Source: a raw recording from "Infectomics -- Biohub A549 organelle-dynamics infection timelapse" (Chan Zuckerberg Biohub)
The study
The archive films live A549 human lung adenocarcinoma cells carrying fluorescent reporters on a combined label-free and light-sheet microscope, with or without flavivirus. With this marker it holds 9 uninfected fields (well A1) and 45 dengue fields (wells A2, A3, B1, B2, B3).

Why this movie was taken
It is one of the dengue fields (MOI 5), part of a systematic collection on organelle dynamics during infection; it was not chosen for what it shows. Left panel: fluorescence; green is G3BP1, a cytosolic protein that can gather in stress granules; magenta is pAL40, a viral infection reporter. The record does not explain how pAL40 works; from general knowledge, such sensors are anchored in the endoplasmic reticulum and move into the nucleus when cut by the viral protease. Right panel: label-free phase of the same field, one plane. 67 frames, 30 min apart, from 5 h to 38 h after infection (archive's hours post perturbation); 0.227 µm per pixel. Fluorescence is a projection that may not span the full cell depth, with gamma 0.7 and fixed contrast; the brightest parts can saturate. Bleaching, drift and focus are uncorrected.

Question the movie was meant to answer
Do the distribution of G3BP1, the reporter signal and the cells' appearance change over time after dengue virus is added, and if so, when and in which cells?

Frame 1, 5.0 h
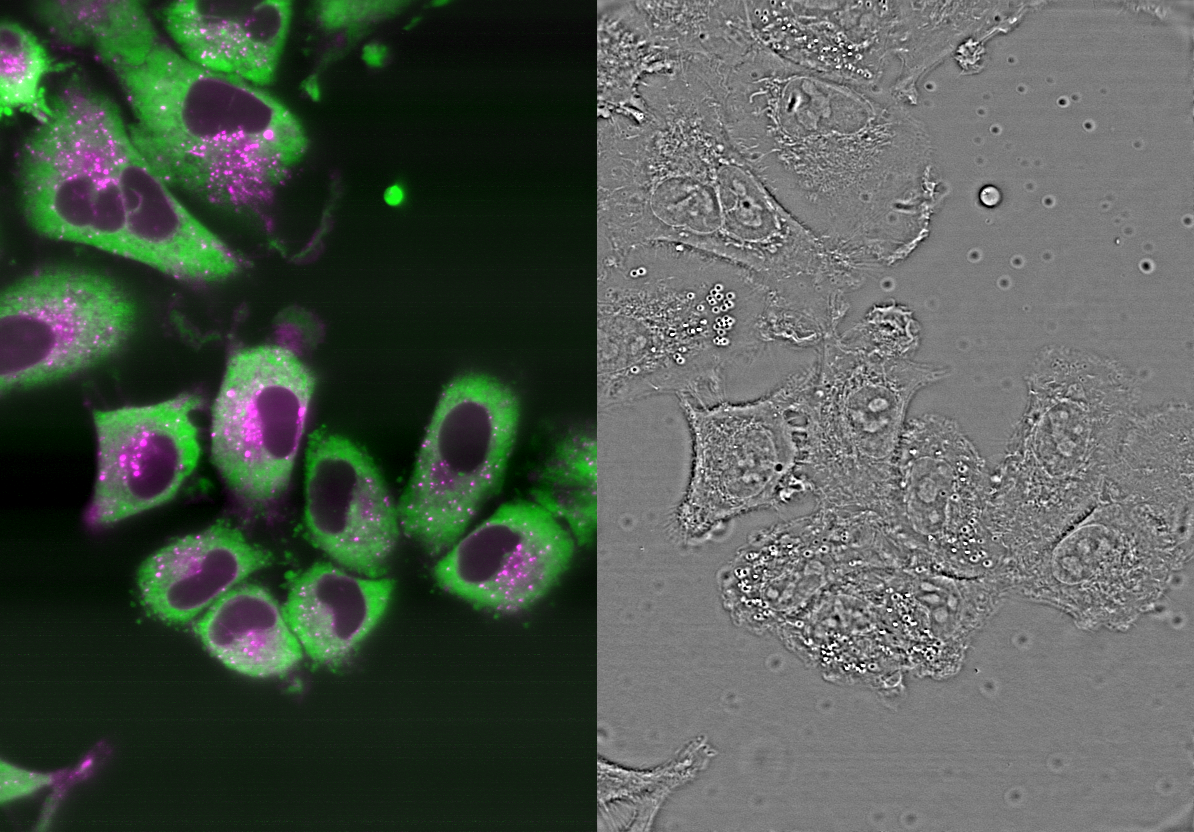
These A549 lung epithelial cells carry G3BP1, an RNA-binding protein that normally stays dispersed in the cytosol. When translation initiation stalls, G3BP1 can bind the released mRNAs and condense them into stress granules. Dengue virus tests that response: its RNA genome is translated at the endoplasmic reticulum and copied on remodelled ER membranes. In other work, flaviviruses often blunt granule assembly. The second marker, pAL40, probably sits on the ER until the viral protease cuts it and frees a fragment to enter the nucleus, so a bright nucleus would report viral protein production.

At 5 h the cells show neither response. G3BP1 fills the cytoplasm smoothly and is excluded from the nuclei, with no granules, so there is no sign of a stress-granule response. pAL40 is concentrated in puncta beside the nucleus, with only a weak nuclear haze; these look more like Golgi-area or endolysosomal compartments, or reporter aggregates, than a plain ER network. The amount varies from cell to cell even before any nuclear shift. The cells are spread and attached in small islands, with intact nuclei and clear nucleoli, and several hold clusters of refractile bodies, probably lipid droplets or vacuoles. Virus may already be inside, but this frame cannot show which cells are infected.

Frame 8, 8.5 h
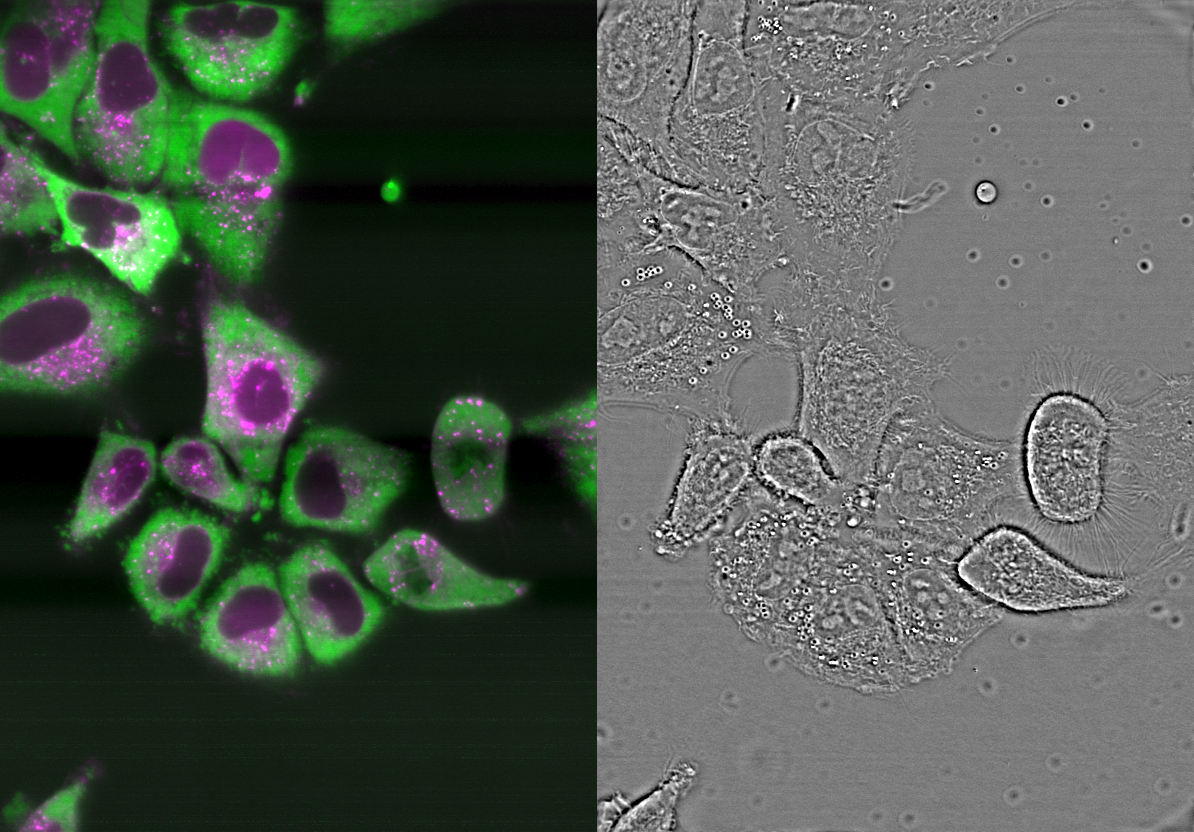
The cells are still cycling. One of the central cells rounds up and loses its nuclear boundary by 7.5 h, splits by 8.0 h, and its daughters are rebuilding nuclei and re-spreading by 8.5 h. Two neighbours on the right have now rounded. The upright one is clearly mitotic: retraction fibres hold it to the substrate, G3BP1 floods the former nuclear space around a darker zone, probably chromosomes and spindle, and the pAL40 puncta are dispersed. The tailed one is probably entering mitosis too.

Diffuse pAL40 also rises inside some nuclei, most clearly in the large upper cell from about 7.5 h and in the central cell beside the dividing pair. Early viral protease cleavage could explain this, but the dividing cell's nucleus also brightened beforehand and overlying puncta add signal, so a cell-cycle or projection effect remains possible. The large cell at the left edge stays dark in its nucleus. G3BP1 remains dispersed, with no clear stress granules.

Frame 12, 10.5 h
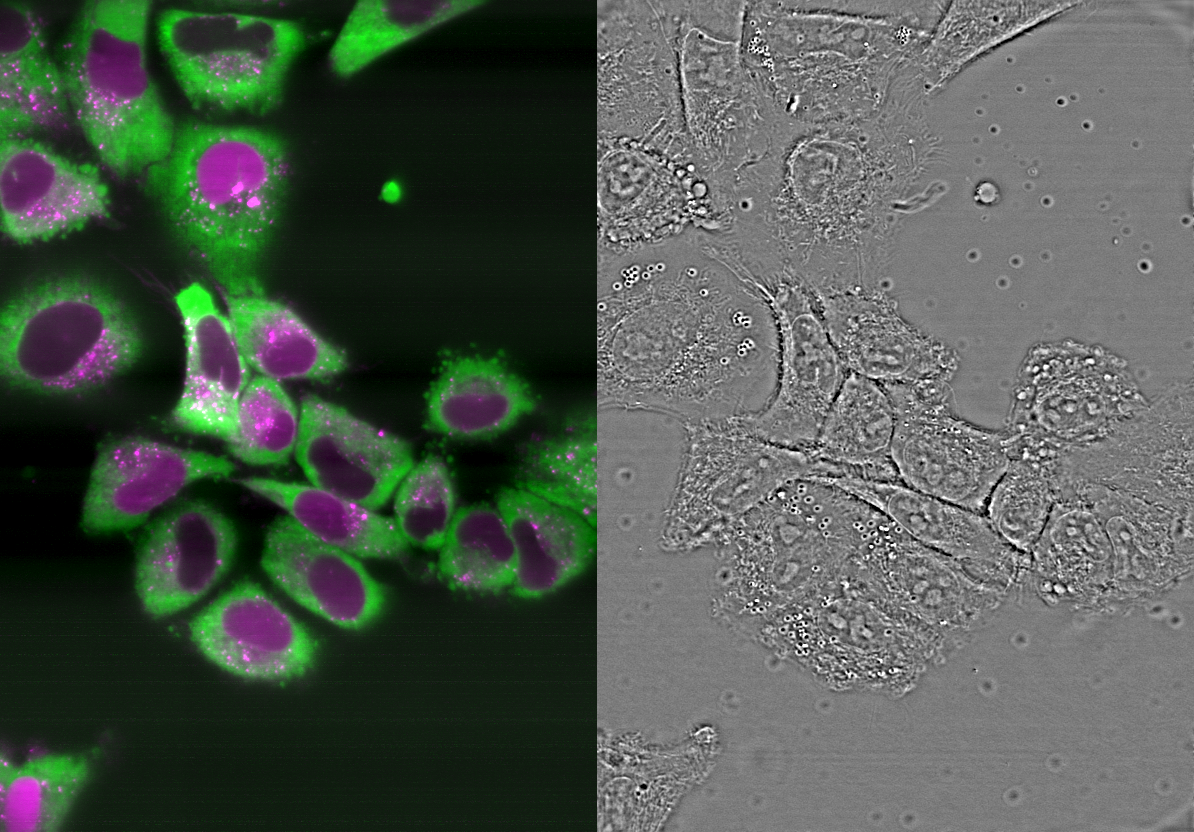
The cells complete a burst of divisions while pAL40 keeps building up in some nuclei. Both rounded cells on the right have split by 9.0 h, confirming the tailed one was in mitosis, and their daughters are flattening with rebuilt nuclei by 10.5 h. The central cell rounds up by 9.0 h, divides by 9.5 h and re-spreads, so infection, if present in these cells, has not blocked division.

That central cell's earlier nuclear rise therefore preceded mitosis and is weak evidence of infection. The large upper cell argues the other way: its nuclear pAL40 climbs steadily without division, as expected if viral protease is releasing the reporter for nuclear import. The cell at the lower-left corner now has a very bright nucleus too, while the large left-edge cell remains dim.

G3BP1 stays dispersed. The small G3BP1-filled beads fringing some re-spreading daughters are probably membrane blebs rather than stress granules. The cell with most G3BP1 crawls into the central cluster, its nucleus still dim.

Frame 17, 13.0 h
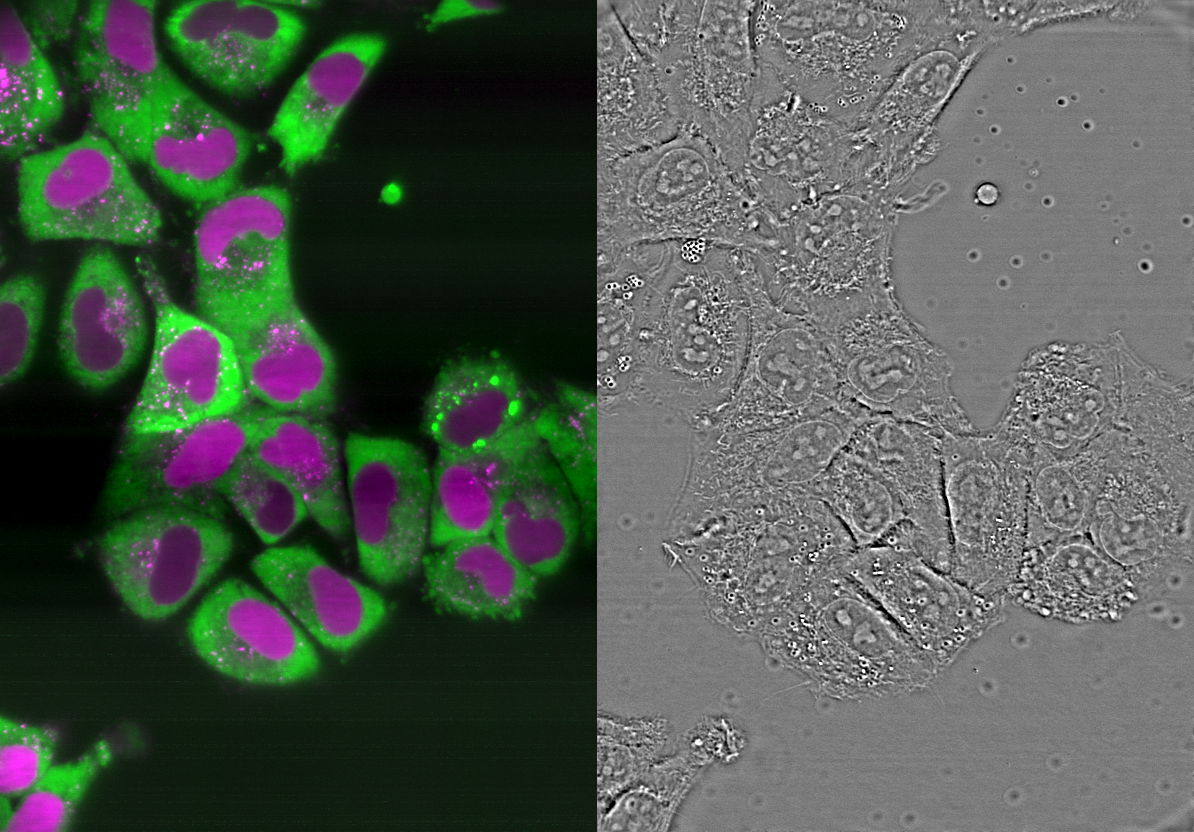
Cleaved reporter is probably reaching the nuclei of most cells now, the expected sign of viral protease activity. Nuclear pAL40 climbs between 10.5 and 13.0 h without division in the high-G3BP1 cell, dim until now, and in the lowest cell of the island.

Two mitoses help test this reading. The large upper cell does divide, so my earlier "without division" argument for it no longer holds. When its nuclear envelope breaks down by 12.0 h, diffuse pAL40 spreads through the cell; both daughters are brightly nuclear again by 13.0 h, as expected of a soluble fragment being re-imported. The dim left-edge cell rounds by 11.5 h and is splitting at 12.0 h, yet its daughters stay relatively dim, so division alone does not make nuclei bright.

The first candidate stress granules form in one cell on the right, a daughter of the upright cell that divided at 9.0 h. G3BP1 bodies appear abruptly at 11.0 h, enlarge and persist. They reach about four times the G3BP1 level of the cell around them and several hug the nucleus, whereas the beads along its margin, there since it re-spread, are no brighter than the cytoplasm; that favours condensates over blebs. Its nucleus is still fairly dim, so strong reporter cleavage is not a precondition. Elsewhere G3BP1 stays dispersed.

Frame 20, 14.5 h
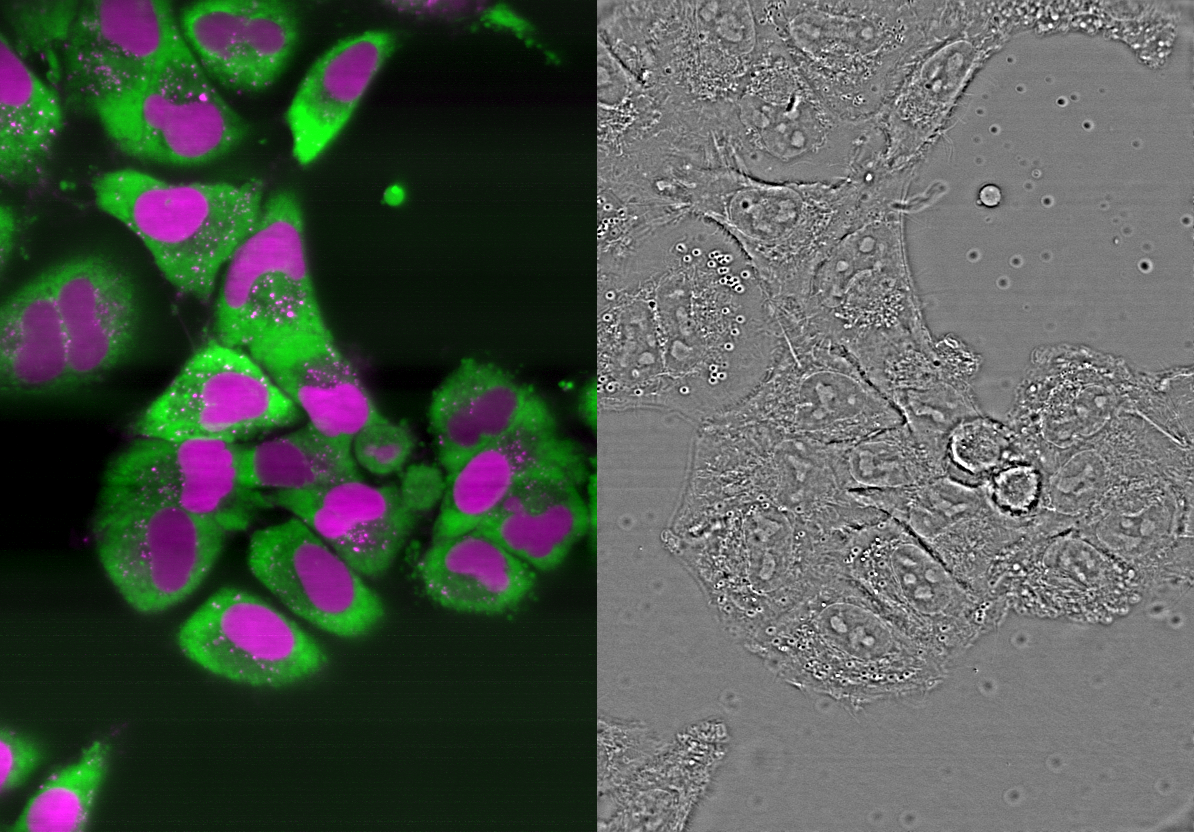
A late division appears to be undoing itself at the left edge. The two daughters, separated by a clear gap at 13.0 h, meet and by 14.0 h their nuclei lie in one continuous G3BP1-filled cytoplasm; by 14.5 h phase shows one broad, flat cell outline around both. Probably abscission never finished and the intercellular bridge reopened, leaving a binucleate cell, though cell fusion or tight overlap is possible. A single case cannot be pinned on dengue, since A549 cells also fail cytokinesis without virus.

Division still succeeds elsewhere: the tall cell beside the right cluster rounds by 14.0 h and splits by 14.5 h.

The candidate stress granules in the right-hand cell dissolve, about three hours after they formed: they shrink by 14.0 h and are gone by 14.5 h, with G3BP1 dispersed again. The marginal blebs remain, so bleb retraction does not explain the loss. Translation has probably restarted there. Nuclear pAL40 keeps rising, including in the binucleate cell and several central cells, without a lasting granule response. In the lower daughter of the large upper cell, the nucleus curves around a rounded patch of cytoplasm holding pAL40 puncta, possibly a growing Golgi or ER mass.

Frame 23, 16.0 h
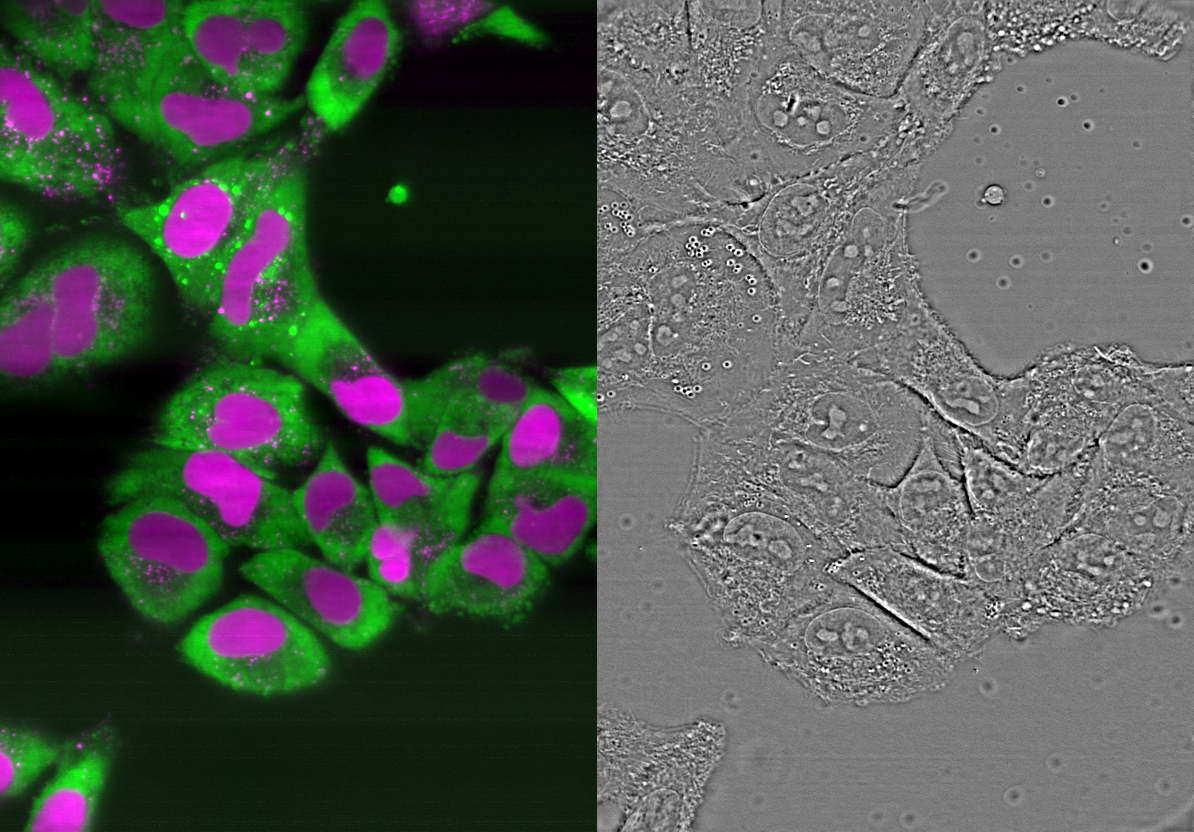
A second candidate stress-granule response begins in the upper central cell, whose nucleus, unlike that of the earlier right-hand cell, is strongly pAL40-positive. A few G3BP1 bodies appear near its outer edge by 15.0 h, then become larger and more numerous, and at 16.0 h they are scattered through the cytoplasm around the nucleus, with no matching blebs in phase. Probably translation initiation has stalled here and G3BP1 is condensing with released mRNAs; viral RNA sensing through PKR is one possible trigger, but the movie does not show the cause. A few bodies also lie around the elongated nucleus next to it by 16.0 h, though the two cells overlap. Other cells with equally bright nuclei keep G3BP1 dispersed, so reporter cleavage alone does not predict granules.

The latest daughters flatten and regain pAL40-containing nuclei by 15.0 h, while the left-edge cell remains binucleate. One bright central nucleus becomes compact and lobed between neighbours, from squeezing or possibly early damage.

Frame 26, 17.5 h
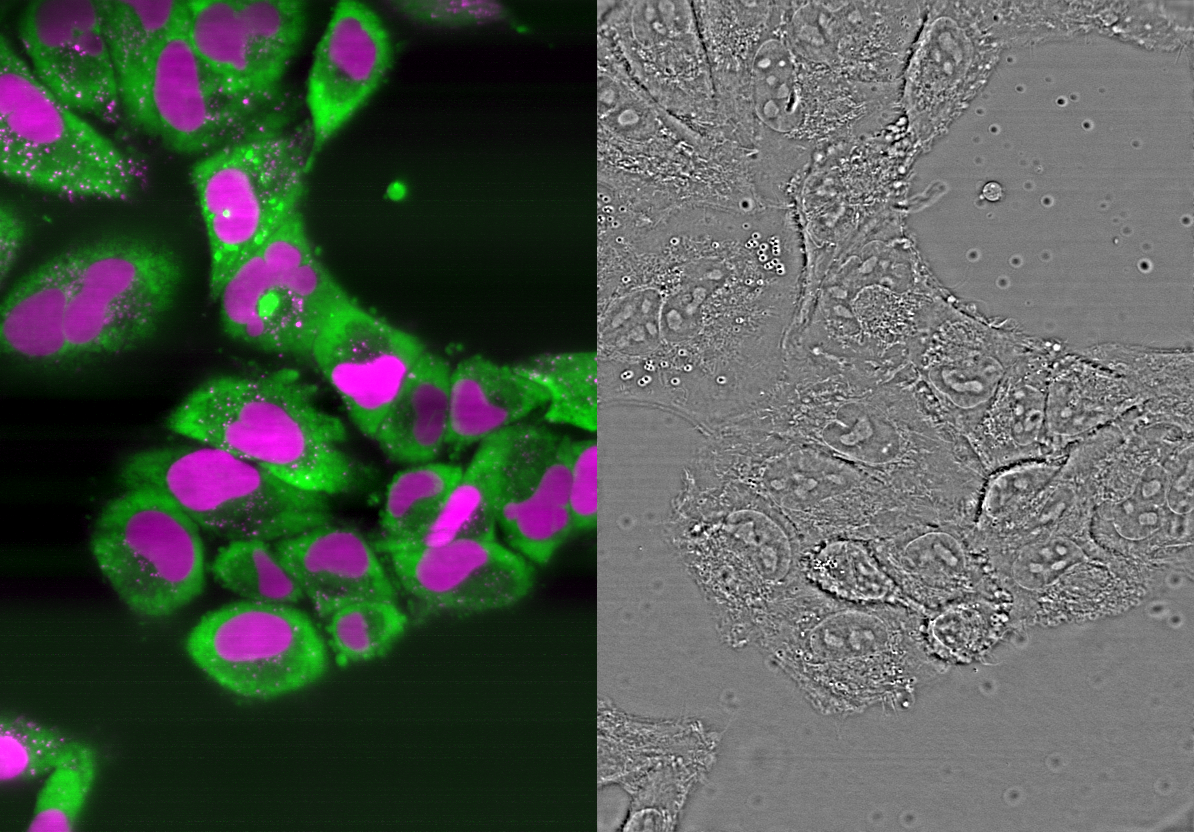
The candidate stress-granule response persists and takes two forms. The upper central cell keeps many separate G3BP1 bodies around its strongly pAL40-positive nucleus. In its neighbour, the elongated nucleus folds around a new G3BP1 focus from 16.5 h; by 17.5 h the focus is a single large body in the nuclear hollow, and the nucleus is curved and multilobed. Granules may have been carried along microtubules and merged near the centrosome, but an aggresome-like deposit is also possible. This nucleus was already hollowed around a rounded, G3BP1-poor patch at 14.5 h, two hours before the focus appeared, so the body probably settled in an existing niche rather than making it.

Division continues beside this stress: a cell at the island's lower edge is in metaphase at 16.5 h, splits by 17.0 h, and its blebbing daughters regain pAL40-containing nuclei and begin re-spreading. The compact central nucleus that I flagged as possibly damaged is now smooth and elongated, which favours squeezing. Most bright-nucleus cells still keep G3BP1 largely dispersed.

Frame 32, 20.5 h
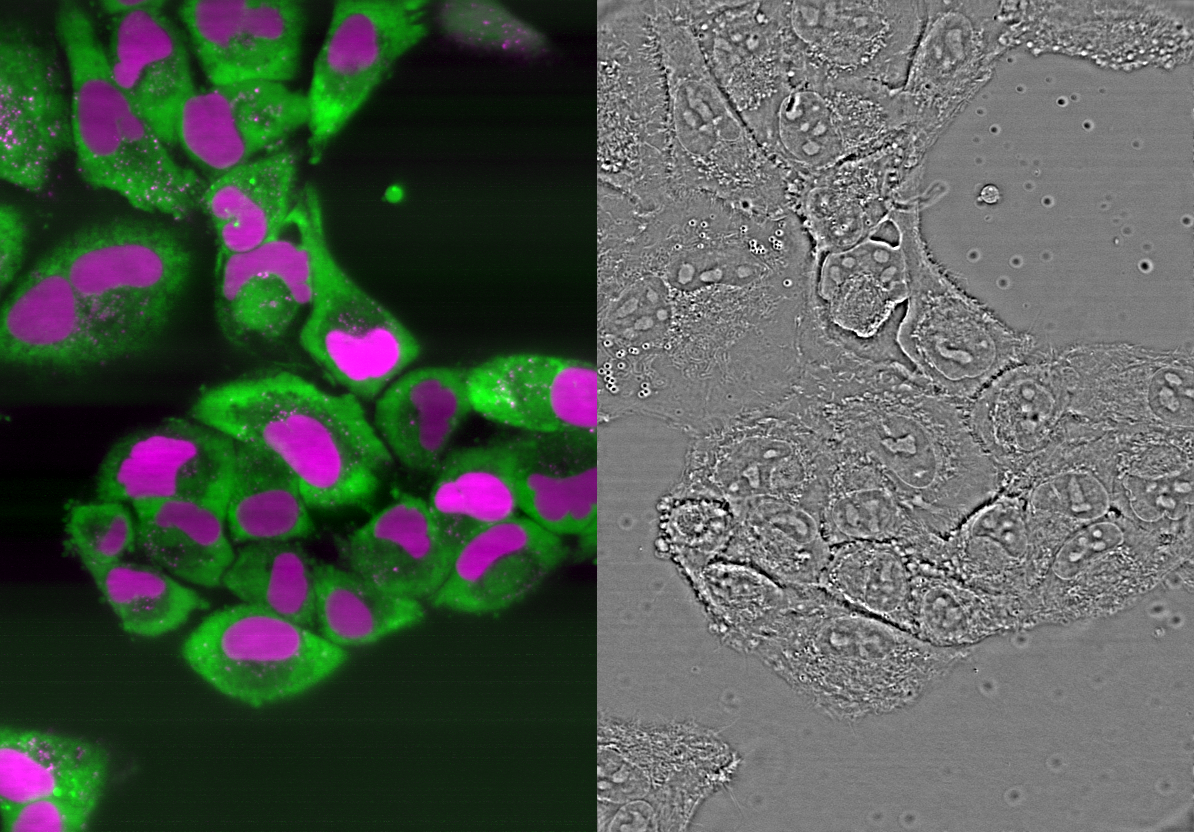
Both candidate stress-granule responses are resolving, but the affected cells do not regain normal nuclear shape. In the elongated-nucleus cell, the compact G3BP1 body loosens from 18.5 h into a larger, rounded zone that dims by 20.5 h. This spreading argues against a stable aggresome and fits condensate dissolution. The nucleus stays wrapped around this zone as a cap after the body has dispersed, so the dense body is not needed to hold the indentation. Phase shows granular material in the hollow; in other work Zika and dengue viruses gather ER into large perinuclear replication compartments (PMC10754076), one possible cause, but G3BP1 and pAL40 cannot identify them. That cell also contracts, opening gaps with its neighbour.

In the upper central cell, the scattered bodies gather beside the nucleus, then mostly disappear by 20.0 h, while the nucleus pinches into lobes from 19.5 h. Shorter responses come and go elsewhere: small bodies flank the nucleus of the cell just above at 18.0-18.5 h, and larger ones appear in a lower-left corner cell at 19.5-20.0 h.

A pAL40-positive cell at the island's left edge rounds by 20.0 h and splits by 20.5 h, so reporter cleavage has not blocked mitosis. An upper cell also rounds at 18.5-19.0 h, but only one product, with a dumbbell-shaped nucleus, is in view afterwards, so its division may have been incomplete.

